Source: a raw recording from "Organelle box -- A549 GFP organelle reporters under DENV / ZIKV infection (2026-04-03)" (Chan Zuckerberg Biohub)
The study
Live A549 human lung adenocarcinoma cells, each well carrying one GFP-tagged organelle marker, were filmed uninfected (two wells) or after Dengue or Zika virus was added, on a spinning-disk confocal.

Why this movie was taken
It is one uninfected control field (well B4) among 17 control, 8 Dengue and 9 Zika fields with this marker, collected for comparison and not chosen for what it shows, so it may be uneventful. Left panel: GFP-tagged RPL36, a marker for ribosomes, as a maximum projection that may not span the whole cell depth; gamma 0.7, fixed contrast, brightest parts can saturate. Right panel: label-free phase of the same field, one plane, reconstructed from brightfield. Scale 0.352 µm per pixel; fluorescence is reduced in size. Only 4 frames, at 0, 6, 12 and 18 h after the first frame; no virus was added to this well. Cells can move, divide or detach unseen between frames. No correction for bleaching, drift or focus was added. No channel reports infection, and fields of one well may overlap.

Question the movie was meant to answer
What do the RPL36 signal and the shape, number and arrangement of uninfected cells look like over 18 h, as a baseline for the infected wells?

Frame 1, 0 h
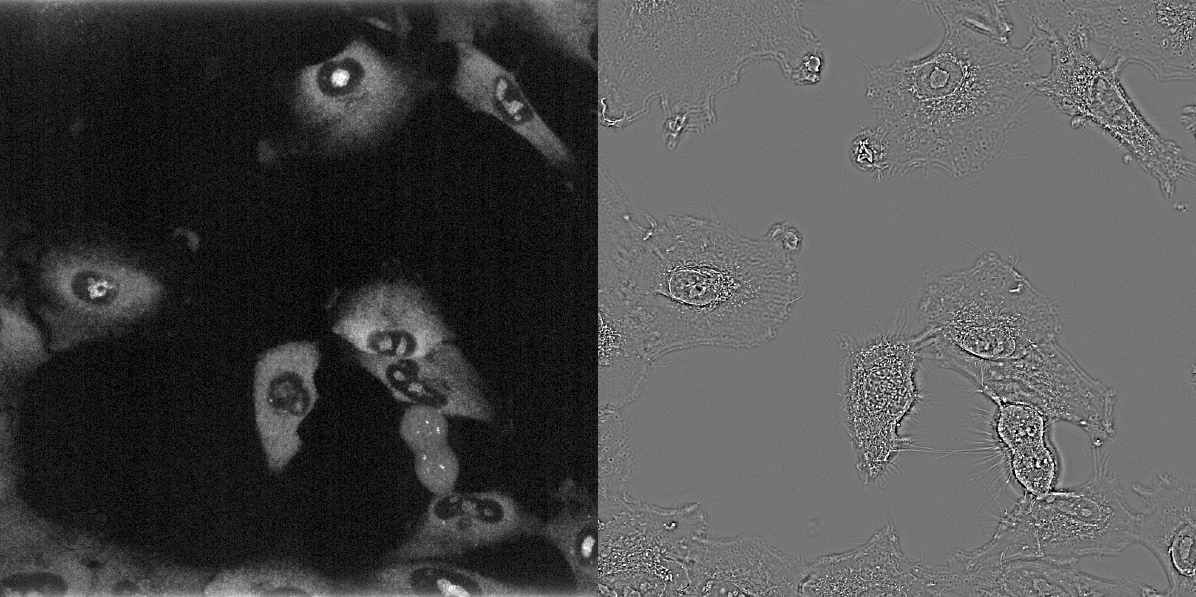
These are A549 lung adenocarcinoma cells, and GFP-tagged RPL36, a protein of the large (60S) ribosomal subunit, shows both ends of ribosome production. Ribosomal proteins are made in the cytoplasm, imported into the nucleus and assembled with rRNA in nucleoli; the subunits are then exported to translate. Dengue and Zika depend on host ribosomes, so this virus-free well shows how the marker and cells behave without infection.

Most cells are in interphase with active-looking ribosome assembly: RPL36 fills the cytoplasm, is sparse in the nucleoplasm and concentrates in one to several nucleoli. It fades toward the thin, spread margins, where there is less cytoplasm. The culture is sparse, with broad, flat cells bordering open substrate that covers over two-fifths of the field.

One thickened, two-lobed cell tethered by retraction fibres is probably dividing. Its waist is still about 11 µm across, against lobes of about 15 µm, so a cleavage furrow there would be only part-way in. RPL36 is nearly uniform, with no dark nuclei or large nucleoli, as expected when mitosis dismantles both; the few bright puncta in each lobe may be nucleolar remnants or early reassembly sites, though protein aggregates are possible. A neighbouring fibre-fringed cell has only faint nucleoli and small nuclear puncta, perhaps from entering or having recently left mitosis, or from nucleolar stress; one frame cannot decide.

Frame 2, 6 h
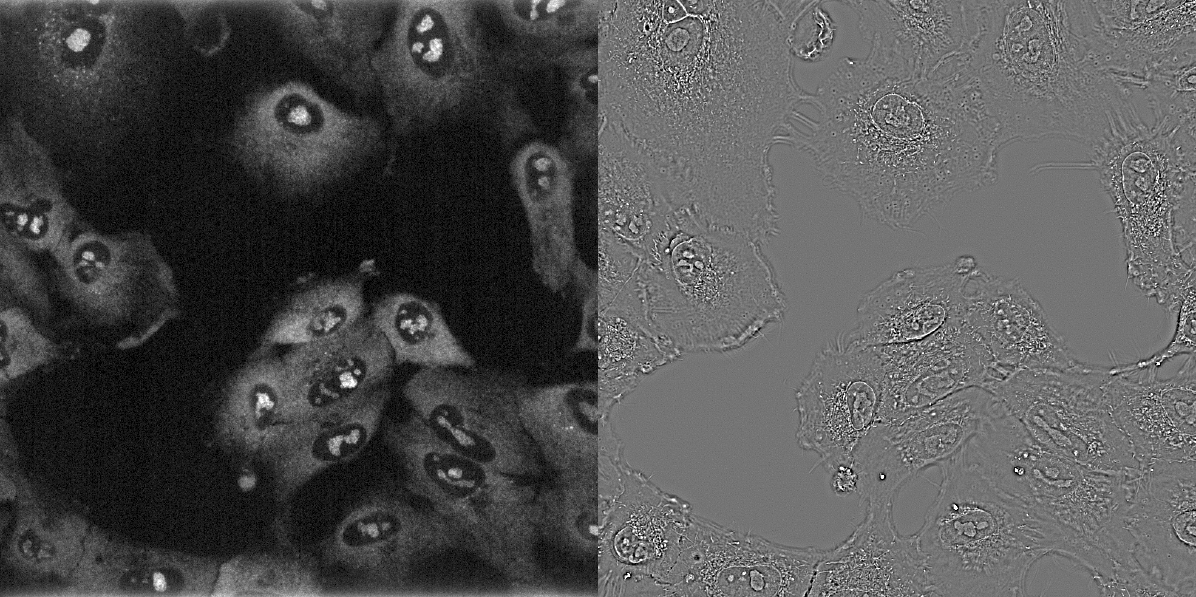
Cells have spread and crowded into the field, halving the open substrate to about a fifth of it and roughly doubling the nuclei in view. The dividing pair has left mitosis: no thick, fibre-tethered lobes remain, and a flat, closely packed group of about five cells now lies in that part of the culture. Two flat neighbours, the cell with faint nucleoli and two daughters would together make five, but the gap is too long to trace individuals. Every nucleus in the group excludes RPL36 from its nucleoplasm and has clear, often lobed nucleoli. If the daughters are among them, they have re-formed nuclei and restarted 60S assembly within 6 h. Since no cell in the group still has faint nucleoli, lasting nucleolar stress is less likely than passage through mitosis.

Several of the added nuclei lie near the field's edges, so migration and perhaps unseen divisions both contribute. One arrival is a large cell at the upper left with scattered RPL36 puncta; a second nucleus and a small rounded body beside the first are already partly in view. The left-hand cell has a thickened, RPL36-containing edge facing open substrate, probably a ruffling or retracting lamella. Typical nucleolar RPL36 is about the same as at 0 h, with wide differences between cells, so nothing here suggests a change in ribosome assembly.

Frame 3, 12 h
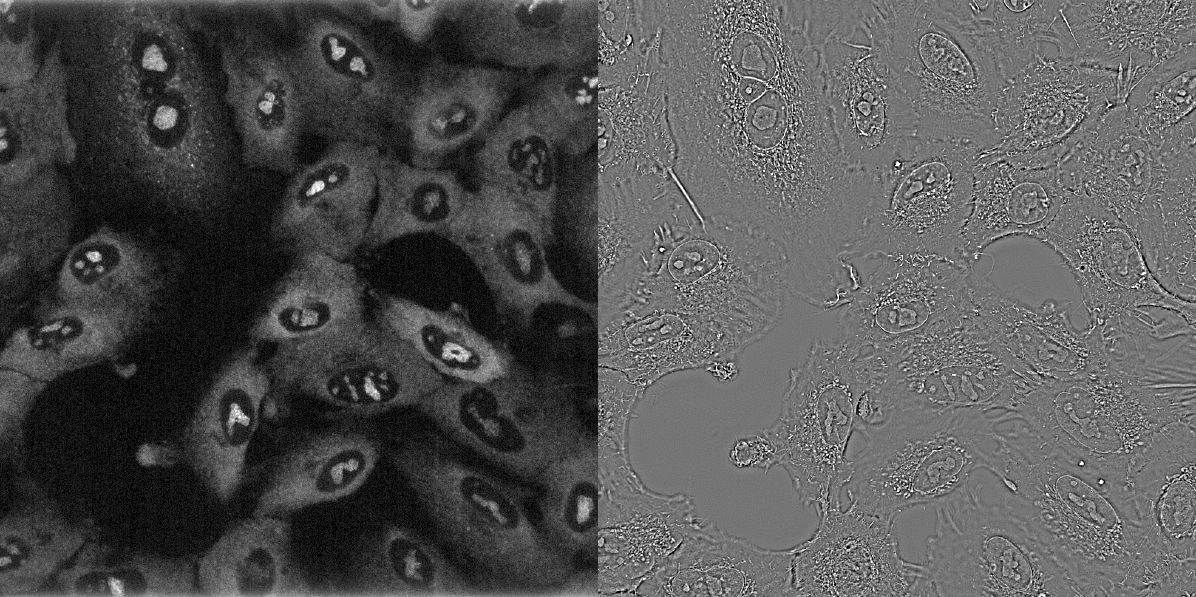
The uninfected cells are closing the open substrate by spreading and migrating: bare area has dropped from about a fifth of the field to about 7%. A sheet of cells now occupies the upper right and meets the central group, leaving a gap about 40 µm wide; the larger remaining opening lies to the left of that group. The gap's smooth, concave margin suggests cell edges under tension between adhesions, probably supported by contractile actin. The central five cells can be matched tentatively by position and nucleolar pattern, including the nucleus with many separate nucleoli. They have elongated and loosened apart, with no sign that they divided. No mitotic cell is visible, so incoming cells may explain much of the rise in nuclei, although unseen divisions elsewhere remain possible.

RPL36 still marks cytoplasm and nucleoli, and its typical nucleolar level is unchanged although several newcomers have dim nucleoli. A bottom-edge cell has one large nucleus with only a trace of nucleolar RPL36. One bright nucleolus has a hollow centre, perhaps a nucleolar cavity. The large upper-left cell has moved about 40 µm into the field, bringing both nuclei and the small body between them fully into view, so it is binucleate and did not become so here. Such variation belongs in the virus-free baseline.

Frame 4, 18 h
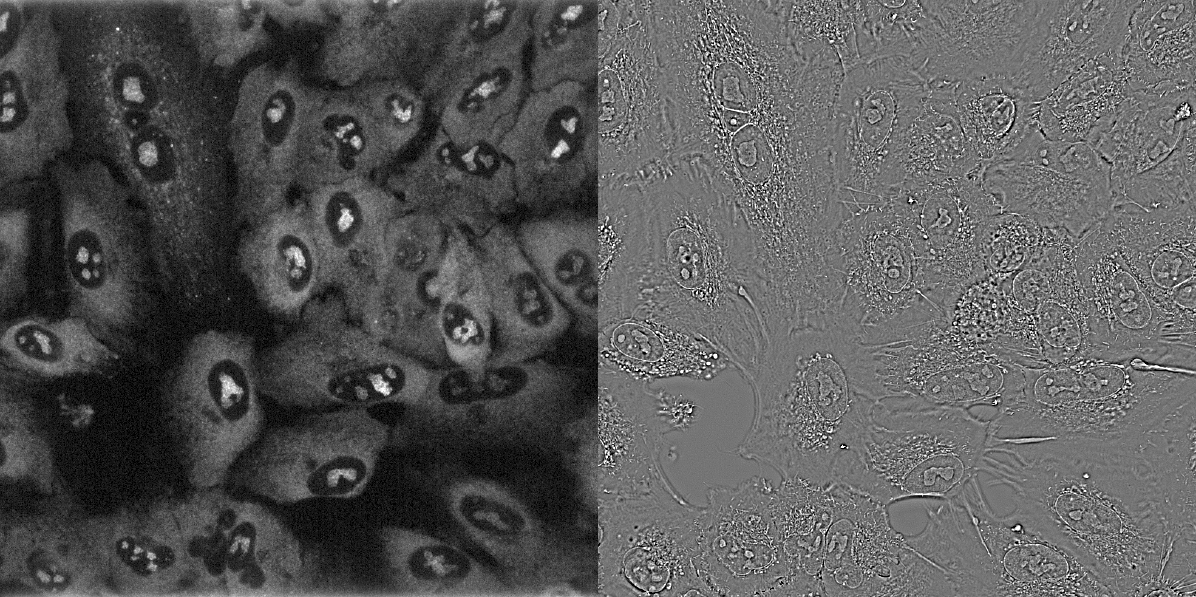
The cells have closed the upper-right gap, and whole cells have moved in: at least two nuclei now lie where bare substrate was, and neighbours meet and locally overlap there. The bright cell with the hollow nucleolus has turned and appears to overlap a neighbour's nucleus. Its cavity is still recognisable, which suggests a lasting nucleolar feature. The left and lower openings have also shrunk, leaving about 2% of the field bare. Stretched fibres and taut edges around the opening below the centre suggest cells under tension as they fill it.

No rounded mitotic cell is visible, and the many-nucleoli cell and the binucleate cell persist without visible division. Nucleoli remain bright in most nuclei, including several upper-right cells, consistent with continuing 60S assembly. One granule-rich cell in the closed area has only faint nuclear puncta and weak nuclear exclusion of RPL36. Recent mitosis, nucleolar stress or overlying cytoplasm could explain it. At the bottom edge, where a cell had a single large nucleus with a faint nucleolus, there is now a cluster of RPL36-poor lobes beside a nucleus with bright nucleoli. If it is the same cell, it may have passed through a faulty mitosis unseen; overlapping neighbours could look alike. This cluster and an isolated, dim cell fragment show that nuclear irregularity and some shedding or damage also occur without virus.

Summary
Uninfected A549 cells make ribosomal proteins in the cytoplasm, import them into the nucleus and assemble them with rRNA in nucleoli, then export the subunits for translation. RPL36 fits this cycle throughout: it fills the cytoplasm, is sparse in the nucleoplasm and concentrates in nucleoli, and its typical nucleolar signal stays nearly constant. At 0 h, sparse, spread cells bordered open substrate, and one two-lobed cell, probably dividing with its furrow part-way in, had diffuse RPL36 without clear nuclei or large nucleoli. By 6 h it was gone and a compact central group all had clear nucleoli, consistent with nucleolar rebuilding, though the daughters could not be traced. By 12 h cells had loosened from that group and a sheet had advanced around an upper-right gap, which whole cells had filled by 18 h. Bare substrate fell from about 43% of the field to 21%, 7% and 2%. Visible nuclei rose from roughly ten to about thirty, about doubling in the first 6 h. That is too fast for division alone, so migration probably contributed much of it, with unseen divisions possible. From 6 to 12 h, tentatively matched cells moved in different directions, which argues against a large field shift then.

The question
The movie answers this partly. All four frames show the baseline RPL36 pattern: cytoplasmic signal, dark nucleoplasm and nucleoli that vary in number, shape and brightness. The 0 h frame adds a probable dividing cell; 6 to 18 h show crowding, gap closure and a binucleate cell; a notched nucleus is present at 6 and 12 h; 18 h shows a cluster of nuclear lobes and a cell with weak nucleoli. Infected cells with these features therefore need not owe them to virus. Two other uninfected fields, one from each control well, also filled in over 18 h and contained some notched or lobed nuclei. Six-hour gaps prevent reliable lineages and division rates. Brightness is not a measure of ribosome production, because focus, expression, bleaching and saturation can all alter it, although saturation is negligible here and no steady fading is seen. A few fields cannot define the full range across wells.

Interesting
1. The large upper-left cell has two nuclei with a small, dark, micronucleus-like body between them (partly in view at 6 h, clear at 12 and 18 h), and scattered cytoplasmic RPL36 puncta. Failed cytokinesis or a senescence-like state could explain it; puncta might be lysosomes, aggregates or autofluorescence. Binucleation is fairly certain, the cause is not. DNA and lamin staining, LAMP1, senescence markers and untagged cells would test it.

2. A bottom cell at 18 h has a cluster of RPL36-poor nuclear lobes, some without RPL36-bright nucleoli, where at 12 h there was one large nucleus with a faint nucleolus. Faulty chromosome segregation or mitotic slippage in between is possible, as are overlapping cells. Confidence is low to moderate. A z-stack with a DNA label, filmed every few minutes, would decide.

3. Some nucleoli have dark centres, including one tentatively matched from 12 to 18 h and a ring of foci in the left cell at 0 h. These may be nucleolar cavities or separate foci. The appearance is clear, the meaning uncertain. Markers for fibrillarin, NPM1 and nascent RNA, at higher resolution, would show which compartment lies inside.

